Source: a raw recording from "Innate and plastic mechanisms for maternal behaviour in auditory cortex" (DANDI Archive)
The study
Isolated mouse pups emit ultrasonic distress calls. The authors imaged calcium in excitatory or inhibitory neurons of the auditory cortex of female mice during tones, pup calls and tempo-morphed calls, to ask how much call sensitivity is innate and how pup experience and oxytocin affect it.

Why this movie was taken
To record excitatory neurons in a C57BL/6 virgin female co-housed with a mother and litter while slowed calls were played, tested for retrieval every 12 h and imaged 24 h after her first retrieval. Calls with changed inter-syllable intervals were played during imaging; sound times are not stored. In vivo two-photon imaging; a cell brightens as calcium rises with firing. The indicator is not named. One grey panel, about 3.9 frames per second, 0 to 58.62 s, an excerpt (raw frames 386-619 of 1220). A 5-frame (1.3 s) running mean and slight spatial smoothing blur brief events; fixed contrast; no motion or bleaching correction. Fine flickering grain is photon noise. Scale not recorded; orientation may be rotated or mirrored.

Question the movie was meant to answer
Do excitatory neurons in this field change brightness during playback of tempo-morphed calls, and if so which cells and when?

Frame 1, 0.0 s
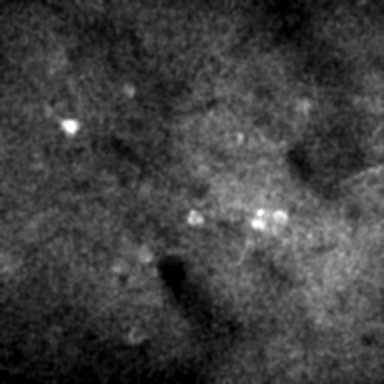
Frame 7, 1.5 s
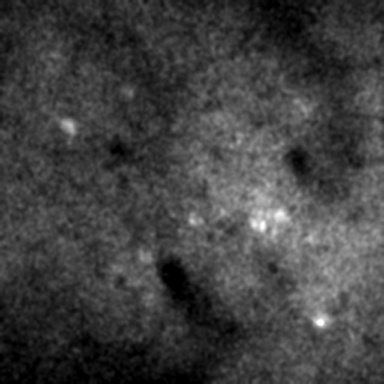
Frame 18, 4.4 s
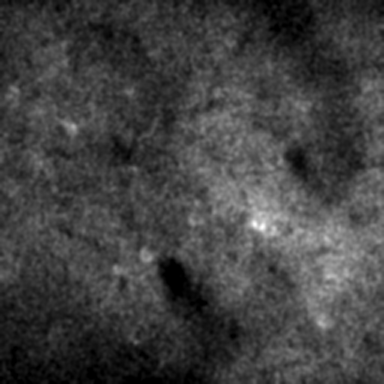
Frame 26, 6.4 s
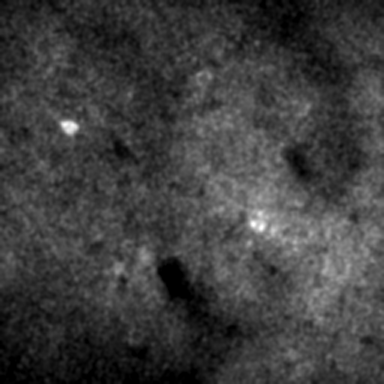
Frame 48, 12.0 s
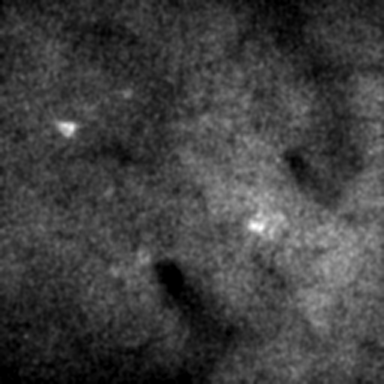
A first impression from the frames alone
Nearly the same set of neurons is active at 0 s and again near 50 s. Seen: the cells bright at 0 s reappear in the same places at 50.2-50.4 s. Most of them are faint for long stretches in between, with only weaker rises near 36 and 43 s. The single soma beside the cluster is bright at 0 s but peaks earlier, at 48.1 s, in the second event. The compact soma across the large vessel peaks after the first event (2.0-2.6 s) but flickers before the second (47.4-48.4 s). Known: sparse cortical groups can recur both spontaneously and after sounds. Inference: this could be a recurring ensemble with stable core members and peripheral members that join at varying times. A call exemplar repeated in the playback would also produce it. The first event is cut off by the start of the excerpt, so its order is incomplete, and a small depth change at the start is not excluded.

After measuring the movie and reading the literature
Three scattered cortical neurons tend to brighten together
In the hearing cortex of one mouse during playback of altered pup calls, three well-separated neurons, perhaps four, that were bright together at the start and again at 50 seconds also tended to rise and fall together in between, while about half of the cells active at either time were not shared.

What speaks against the finding comes first. Sound times are not stored, the rest of the recording was not available, and the other movies of this mouse show another field, so neither a response to calls nor a lasting ensemble could be tested. A blind search for the same cells active at two distant moments gives p = 0.067 here and nothing in the other five movies.

The cells are nevertheless there. All five named cells brighten at 0 s and again near 50 s, although the ring by the large vessel is marginal. The single and compact somata peak 1-3 s before the others in the second event, as described. 'Nearly the same set' is too strong: of 16 traced cells, ten pass in the first event, nine in the second and six in both. The isolated bright cell is active in 64% of frames and tells us little.

What I keep is narrower. Three scattered neurons, perhaps with the ring as a fourth, tend to rise and fall together. All four rise at 3 of 7 peaks, at 0, 36 and 50 s; only two rise at 43 s. Outside both events their mean correlation is 0.49, and it remains 0.39 with the 36 and 43 s rises also cut. Those cells were picked by eye from the events. A fair test, choosing the best four from detected cells on the outer frames and testing the middle, gave 0.23, p = 0.023 uncorrected. It re-found the three but not the ring, and succeeded in none of the five other movies.

Processing is unlikely to be the cause. The 1.3 s running mean lengthens every event, but circular shifts keep that smoothing; the slight spatial blur cannot join cells this far apart; contrast is fixed. The excerpt cuts the first event, so its order is incomplete, and one minute holds few events. Movement peaks elsewhere. Depth change is unlikely for the core but open for peripheral cells.

The cause is inferred. Whole-field brightness slightly leads the core, which suits a change of cortical state or irregular sound responses. No lock to a guessed cycle was found.

The source paper was not readable. The nearest paper opened, PMC6968873, already reports a correlated core with a variable periphery in mouse auditory cortex. What is left is one small instance during call playback.

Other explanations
1) Spontaneous state, movement or arousal (about 45% as source): field-wide rise leads slightly, timing irregular. Untested: no behaviour record. The one clear movement (f46-51) goes with only 2 of 4 cells.
2) Repeated calls (about 35%): calls were being played. Untested directly: no sound times. No lock to a guessed 20-frame cycle (core p 0.93, field p 0.75); the guess comes only from raw lengths 1220, 1280, 1620 being multiples of 20. Irregular or exemplar-selective responses remain possible.
3) Chance plus selection (about 15%): blind overlap p 0.067; held-out r only 0.23; single-seed ranks uneven. Against: correlation outside the events.
4) Depth change: about 8% for the core. Background texture at the two times is not unusually alike (47.9th percentile), and the measure drops at f46-51; that was sideways movement, so its power for depth is unproven. A texture component correlates about 0.6 with single, compact and (239,137) somata and 0.13-0.43 with the core, so depth is open for peripheral cells.
5) Neuropil contamination (about 5%): field partial r 0.41, soma-local map.
Percentages overlap: 1 and 2 divide the source of a real shared signal, 3-5 explain it away.

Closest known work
Nearest: PMC6968873 (opened, passages): two-photon spontaneous activity in mouse auditory cortex, a small strongly correlated core with a variable periphery. Same: area, method, form. Differs: days to weeks and many cells; here one minute, three or four cells, during call playback. Left as new: only the instance in a pup-experienced virgin during morphed calls, with no shown link to either.
PMC8376248 (opened, passages): visual cortex, stable core and changing members over weeks.
PMC6737089 (opened, passages): auditory cortex ensembles of variable size, with and without tones.
PMC12685297 (opened, passages): repeated sounds recruit differing subsets; fits partial overlap.
PMC10372447 (opened, only an abstract passage returned): layer 5 clusters. PMC8387235 (opened, passages): co-housing, no ensemble analysis in passages seen. PMC13171287, PMC7224697 (listing only): cells differ in population coupling.

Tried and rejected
Replay of the whole set at two moments only (Jaccard 0.46; partial repeats at 36 and 43 s). All four cells at every smaller peak, which my first draft implied (true at 3 of 7). Bright cell A as a member. Whole-field brightness as sole cause. Depth change for the core by texture similarity. Playback lock at 5.12 s (absent here; tone movie p 0.034, uncorrected, one of six; not relied on). Same phenomenon in other movies (0 of 5).

